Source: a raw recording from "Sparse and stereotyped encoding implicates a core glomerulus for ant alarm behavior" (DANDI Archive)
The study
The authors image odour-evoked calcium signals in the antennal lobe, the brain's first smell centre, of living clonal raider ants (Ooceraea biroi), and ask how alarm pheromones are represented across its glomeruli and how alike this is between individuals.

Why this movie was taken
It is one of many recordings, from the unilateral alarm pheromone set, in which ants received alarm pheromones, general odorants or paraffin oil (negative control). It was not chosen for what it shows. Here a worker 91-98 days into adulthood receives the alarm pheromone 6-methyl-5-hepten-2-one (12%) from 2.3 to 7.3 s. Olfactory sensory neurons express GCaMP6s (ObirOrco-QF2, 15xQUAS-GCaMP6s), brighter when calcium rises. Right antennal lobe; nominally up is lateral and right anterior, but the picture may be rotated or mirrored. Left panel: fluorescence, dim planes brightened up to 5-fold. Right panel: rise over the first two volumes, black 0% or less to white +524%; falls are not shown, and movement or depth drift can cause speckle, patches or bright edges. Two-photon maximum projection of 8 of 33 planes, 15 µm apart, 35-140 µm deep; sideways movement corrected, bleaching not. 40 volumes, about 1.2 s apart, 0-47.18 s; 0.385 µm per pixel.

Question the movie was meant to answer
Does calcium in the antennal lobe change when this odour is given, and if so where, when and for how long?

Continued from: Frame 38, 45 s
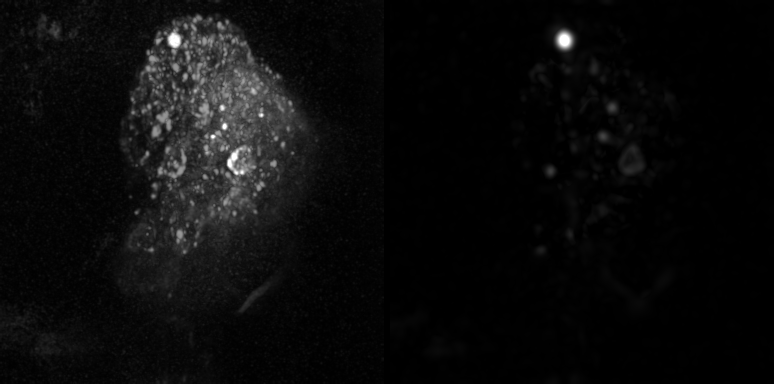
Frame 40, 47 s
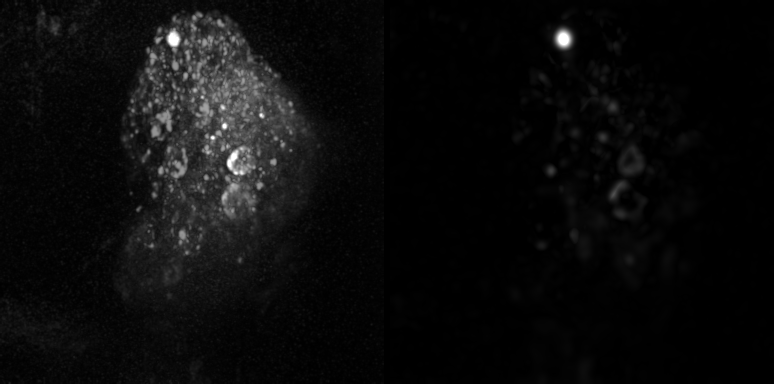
The lobe ends the recording, about 40 s after odour offset, with one probable glomerular response and no broad recruitment. The mid-lobe glomerulus still carries a rise, hollow again, but it has fallen to about half its peak. Onset during odour delivery, a climb to about 20 s, then a slow decline within a stable outline fit calcium in sensory terminals of one receptor type better than drift alone. Drift or lingering odour may still help explain why it has not returned to baseline.

The neighbour below it reappears at 47 s as a nearly complete ring about 16 µm across. The rod-like structure fades and then disappears, and the rounded body near the lower border returns in the same step. This repeated pairing supports a glomerulus rim re-entering the sampled planes, not sensory terminals being driven again.

The punctum new at 45 s dims a little but stays lit as the depth changes, so a calcium rise in one axon swelling remains plausible. The upper-end cluster is still saturated in its centre 16 s after it became distinct, and its late onset and isolation do not tie it to the odour. Weak or brief input elsewhere could be hidden by movement and the wide plane spacing.

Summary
In the ant's antennal lobe, sensory axons sort by receptor type into glomeruli, and GCaMP6s reports calcium in these input terminals, not the lobe's output. One mid-lobe glomerulus brightens faintly at 5-6 s, during odour delivery (2.3-7.3 s), is about 20% brighter by 7 s, climbs until about 20 s and then slowly declines to roughly half its peak rise by 45-47 s. Repeated depth movement makes it alternate between filled and hollow, and brings a neighbouring glomerulus below it in and out of view at 5, 10, 13, 25, 36 and 47 s. Isolated puncta switch on at scattered times, at 7, 21 and 45 s, and those with enough time to follow fade slowly. The strongest rise is a small cluster of probable axon terminals at the lobe's upper end, first distinct at 31 s and largest at 35 s; its saturated area then shrinks, but it is still bright at the end.

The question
Calcium probably does change with 6-methyl-5-hepten-2-one, in one glomerulus and for at least 40 s. Frames at 1, 6, 10, 15, 21, 24, 33, 35 and 45 s share a similar depth, and there the glomerulus rises smoothly and then falls, which movement alone explains poorly. The same glomerulus also brightened from about 8 s in another trial of this ant with this odour, and did not with 4-methyl-3-heptanol. Sparse input agrees with published responses to other alarm pheromones in this species [PMC11265976]. The neighbour's flicker is movement, and the 31 s cluster is not tied to the odour. Depth drift may prolong the late tail. Without this ant's paraffin oil control, and with widely spaced planes, a weak or brief response elsewhere cannot be excluded.

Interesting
1. The mid-lobe response peaks more than 10 s after odour offset and does not reach baseline. Lingering odorant, prolonged firing or slow calcium clearance could each cause this; I am moderately confident of the rise, less of its cause. Measuring odour at the antenna, with paraffin trials and a calcium-insensitive red marker, would separate them.

2. The upper-end cluster and several lone puncta switch on within one or two volumes and then fade slowly, at times unrelated to the odour. A lone punctum behaved similarly in this ant's 4-methyl-3-heptanol trial, at about 30 s. They may be spontaneous events or failed calcium removal in single damaged axons; I am moderately confident of real calcium rises. Long odour-free recordings would test this.

3. Sensory signal in two mid-lobe glomeruli often forms a bright rim around a dimmer or granular core. In honeybees, sensory axon branches stay mainly in the outer part of glomeruli [PMC4148592], so the core may belong to other neurons. I am moderately confident of the rim, less so of its meaning. High-resolution stacks with synaptic and projection neuron labels could test it.

